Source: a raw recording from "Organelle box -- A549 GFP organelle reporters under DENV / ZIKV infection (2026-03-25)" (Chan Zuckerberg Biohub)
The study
Live A549 human lung adenocarcinoma cells, each well carrying one GFP-tagged organelle marker, were imaged in 3D every 6 h on a spinning-disk confocal: two uninfected wells, one Dengue-infected and one Zika-infected per marker.

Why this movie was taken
It is one of 9 Zika fields (well D2) with this marker, collected alongside 9 Dengue fields (C2) and 16 uninfected fields (A2, B2) for comparison. It was not chosen for what it shows and may be uneventful. Left: GFP-tagged H2BC21, a chromatin marker, as a maximum projection that may not span the cells' whole depth, shown with gamma 0.7; the brightest parts can saturate. Right: label-free phase, one plane, reconstructed from brightfield. 0.353 µm per pixel. Four frames, at 0, 6, 12 and 18 h after the first; filming began a few hours after virus was added, and the dose is not given. No channel reports which cells are infected. Cells can move, divide or detach unseen between frames. No correction for bleaching, drift or focus was added. Fields of one well may overlap and are not independent replicates.

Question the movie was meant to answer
Do the chromatin, shape and number of cells in a Zika-exposed well change over 18 h, and if so, how?

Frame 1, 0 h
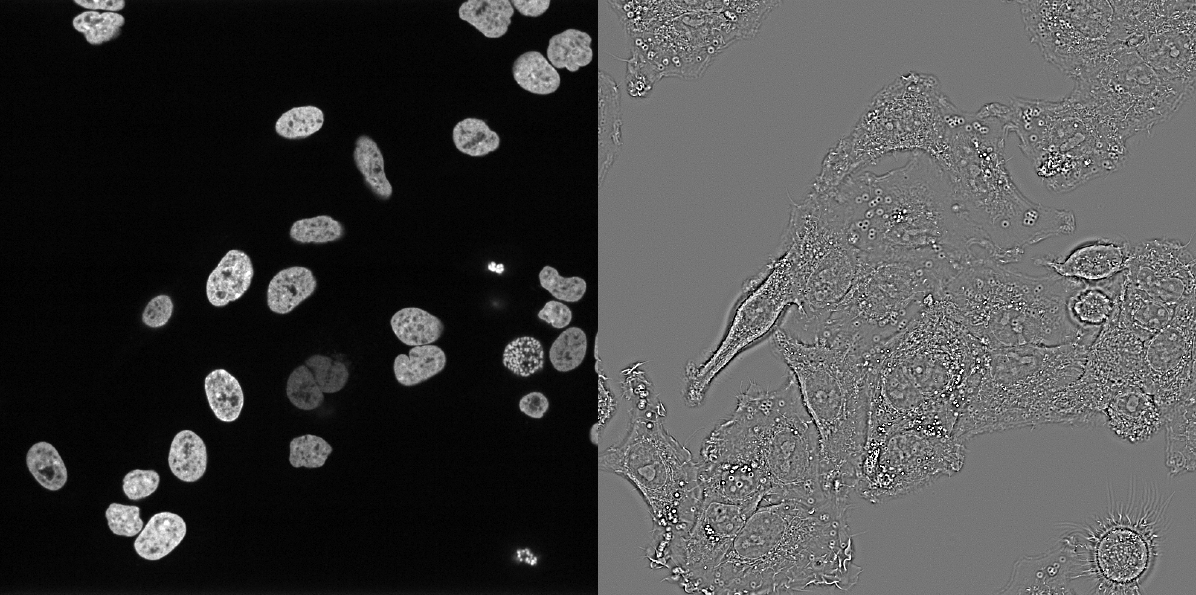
These A549 cells are an adherent lung epithelial cancer line, and GFP-H2BC21 packed into their nucleosomes makes chromatin visible. In interphase, chromatin fills the nucleus and leaves dark nucleoli; mitosis condenses it into chromosomes, while apoptosis collapses it into dense fragments. Zika is an RNA virus that replicates in the cytoplasm on ER-derived membranes, so effects on chromatin would probably be indirect, through stress, cell-cycle changes or death. The experiment asks whether such changes emerge over 18 h, although nothing here marks infected cells.

Most cells are now in interphase: they are flat and spread in patches with open space between them, and their oval nuclei have textured chromatin and clear nucleoli. Some nuclei are indented or lobed, which is common in this aneuploid line (uninfected wells show it too) and not in itself a sign of virus. Two pressed-together nuclei are much dimmer, probably from low reporter expression in a binucleate cell.

The population is already cycling. One round nucleus is packed with fine chromatin threads and granules, as in prophase; uninfected cells show the same pattern. At the edge of the right-hand cluster, two small compact cells touch: one holds a tight, very bright chromatin mass and the other a faint, blurred spot, probably its sister set lying outside the sharply imaged depth, so they are most likely a pair finishing mitosis. An isolated cell about 18 µm across has rounded up on retraction fibres around a cluster of small bright clumps. Its smooth, unblebbed outline favours prometaphase; apoptosis is the weaker alternative.

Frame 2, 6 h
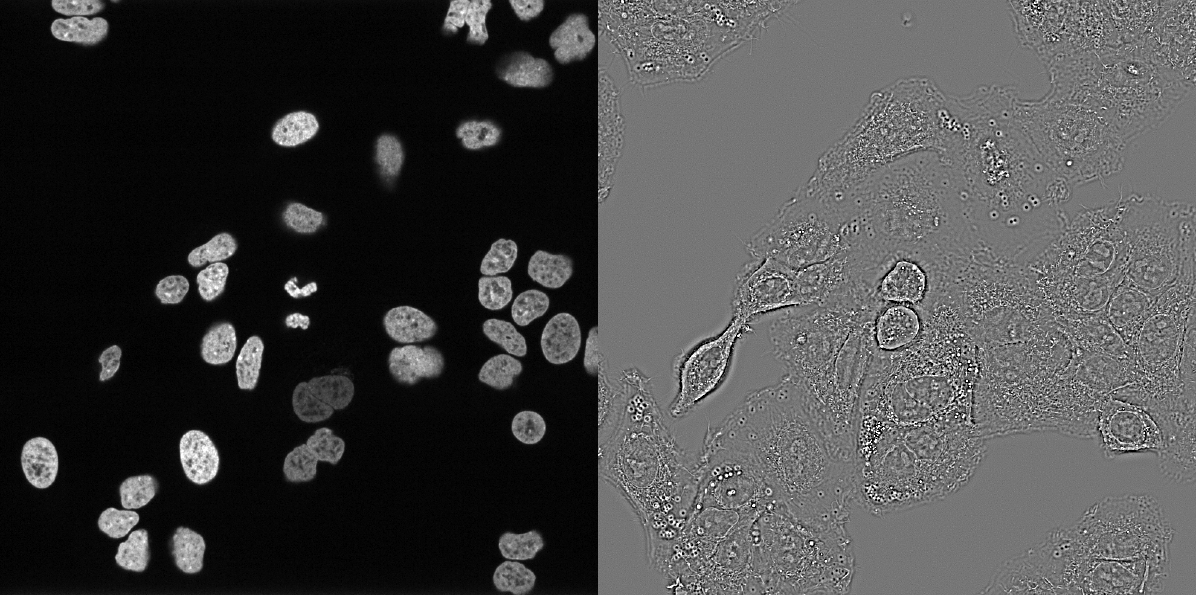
The population is proliferating: visible nuclei rise from 33 to about 41, and several single nuclei have been replaced by close pairs, which migration alone would not produce, so Zika exposure has not stopped the cell cycle here. Two touching, rounded cells near the centre each hold a compact chromatin mass, fitting sister cells in late mitosis, before their chromatin decondenses and they respread. The more angular upper mass may reflect its orientation or uneven segregation.

The isolated rounded cell has probably divided, since two interphase nuclei lie in flat cells at its site. The compact sister pair at the edge of the right-hand cluster has respread with reopened chromatin, and the prophase nucleus has probably finished its division too, as that cluster has gained nuclei.

The spindle-shaped cell at the patch's free edge has probably divided as well: where it held one dim nucleus there are now two similarly dim nuclei, in a tapered cell and a neighbour joined to it by a narrow neck. The outer nucleus is small and creased, which fits a young daughter nucleus squeezed by a narrow body. Just below the dim pair, one nucleus has also become two touching nuclei with no clear cell border between them, perhaps a division without complete cytokinesis.

No clear apoptotic fragmentation is visible, which does not exclude infection without cell death.

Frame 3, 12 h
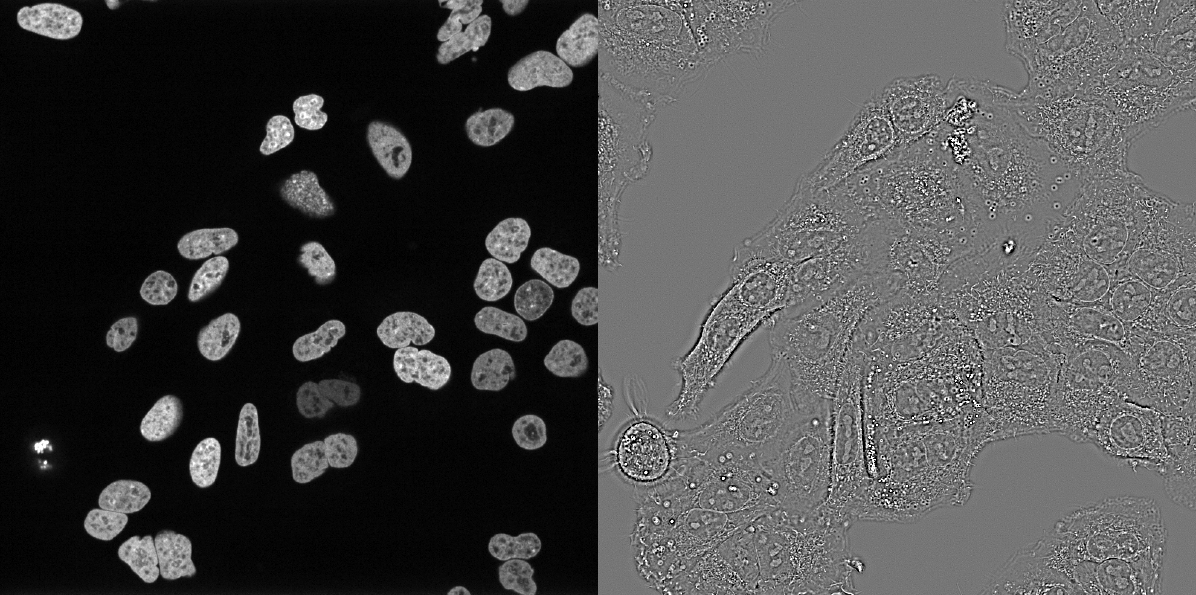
Proliferation continues, and the central mitosis has finished: the two condensed sister masses have been replaced by interphase nuclei in flat, respread cells. Their edges are irregular, but neither has an obvious micronucleus, which weakens the idea of gross missegregation. The bright nucleus at the patch's upper edge has probably given way to two smaller daughters, and the large lower-left nucleus may also have divided. Visible nuclei rise to about 46, though some may have crossed the frame edge.

The two dim sister nuclei of the spindle-shaped cell now lie along one broader, elongated outline, and both are rounder with clear nucleoli, favouring mechanical squeezing over lasting damage.

At the far-left margin, where a flat cell held an oval interphase nucleus, one has rounded up on retraction fibres to about 18 µm. Its very bright chromatin forms two uneven groups about 6 µm apart. The smooth outline without blebs, and the chromosome-like clumps, make mitosis most likely: early anaphase, or prometaphase with chromosomes at different depths. The dimmer group may simply lie deeper, so its unevenness is not good evidence of missegregation.

One nucleus in the upper patch has become finely speckled and larger, without the overall brightening or rounding expected of a normal approach to mitosis; stress is possible. Most other chromatin looks like ordinary interphase, with no population-wide change.

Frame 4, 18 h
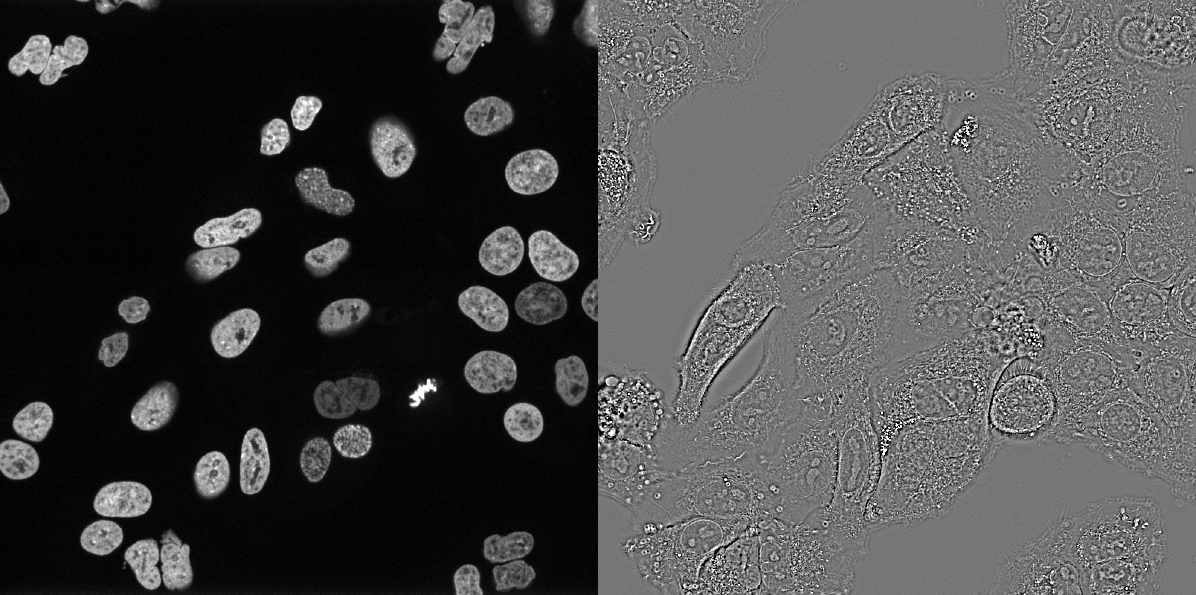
The population is still cycling. Beside the central patch, a cell has rounded up around a single jagged bar of very bright chromatin, which fits chromosomes in prometaphase or metaphase. Below the dim pair, the two touching nuclei have both become finely granular and lost their visible nucleoli, as in prophase; they seem to share one cytoplasm, which would synchronise them. The left-margin mitosis has probably finished, since two interphase nuclei now lie side by side at its site. The large nucleus in the upper-left patch has probably given two lobed daughters. Several right-hand nuclei have enlarged, consistent with interphase growth, and the visible total is about 47.

There may also be some death. Of two adjoining nuclei at 12 h, one probably entered this mitosis; the other is missing, and a granular, blebbed mass with almost no chromatin signal lies near its old site. Alternatively, both nuclei belonged to one cell and merged into one mitosis, which the cell's large size, about 23 µm against 18 µm for earlier mitotic cells, would allow. A blebbed mass at the left margin overlies an intact interphase nucleus, so it may be a respreading daughter or a neighbour, and a granular mass covers blurred nuclei at the upper right. Infection is only one possible cause; rounded, blebbed cells occur in uninfected wells too.

One finely speckled nucleus has stayed so from 12 to 18 h, too long for normal prophase, and has become curved, perhaps from stress. Across 18 h, division dominates, with no population-wide chromatin change.

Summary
A549 cells grow attached and flat, then round up to divide. GFP-H2BC21 follows their chromatin as it condenses into chromosomes and reopens in daughter nuclei. Zika replicates in the cytoplasm, so any effect on this chromatin would probably be indirect.

At 0 h most nuclei were in interphase; one was in prophase, an isolated rounded cell was probably in prometaphase, and a compact pair was finishing mitosis. By 6 h visible nuclei had risen from 33 to about 41, the spindle-shaped cell had probably divided, and two rounded sister cells held condensed chromatin. By 12 h these had respread with interphase nuclei, nuclei numbered about 46, and a cell at the left margin was in mitosis. It had probably divided by 18 h, when another cell was in prometaphase or metaphase, a nuclear pair looked prophase-like, and nuclei numbered about 47.

Open space shrank from about 34% to 21% of the field as the patches grew. One possible death appeared at 18 h, where a granular mass lay near a missing nucleus. The left-margin mass is weaker evidence: it overlaps an intact interphase nucleus, so it may be a blebbing or respreading cell.

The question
The movie answers partly. Visible nuclei rise about 1.4-fold, more than half of it by 6 h, although migration and edge crossings contribute. Chromatin changes in individual cells, mainly with the cell cycle: condensed in some cells at every time point and reopened in their probable daughters. Cells round up and respread, and a few nuclei become lobed or speckled, but no change sweeps the population. Death is at most rare in what can be seen, and cells could be lost unseen. In other work, low-dose Zika left the confluency of wild-type A549 cells unaffected over six days [PMC7349056], so little death here would not rule out infection.

Whether Zika alters any of this is not settled. Under one automatic count, which misses some touching nuclei, three uninfected fields from two wells rose about 1.9-fold, against about 1.3-fold here and 1.4- to 1.6-fold in two other fields of this Zika well. Slower growth is therefore possible, but the Zika fields started denser, come from one well and may overlap, and infected cells are unmarked. Prophase, mitotic and lobed nuclei look alike in the uninfected fields.

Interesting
1. Two adjoining nuclei below the dim pair become finely granular together at 18 h and lose visible nucleoli. They probably share one cytoplasm and enter prophase in synchrony, as binucleate cells can. They appeared to split from one nucleus between 0 and 6 h, and their summed chromatin signal roughly doubled from 0 to 12 h, which fits replication, though a projection measures this loosely. A second division within 18 h would be early, so stress is an alternative. Confidence is moderate. Membrane labelling, phospho-histone H3 and imaging every 10 minutes would test it.

2. A nucleus above the centre stays speckled from 12 to 18 h and bends, in a cell with granular cytoplasm; its total signal stays near its 0 h level. It could be stressed, senescent or infected. The persistence is fairly clear; the cause is a guess. Staining for Zika envelope protein, γH2AX and p21 could separate these.

3. The top-right nucleus becomes jagged by 6 h and is a lobed cluster to 18 h; the upper-left division also yields lobed daughters. Uninfected fields contain similar lobed clusters, so squeezing, missegregation or ordinary aneuploidy explains them as well as virus. Confidence in the shape is moderate, in a viral link low. Lamin and centrosome staining, scored blind against uninfected wells, would help.

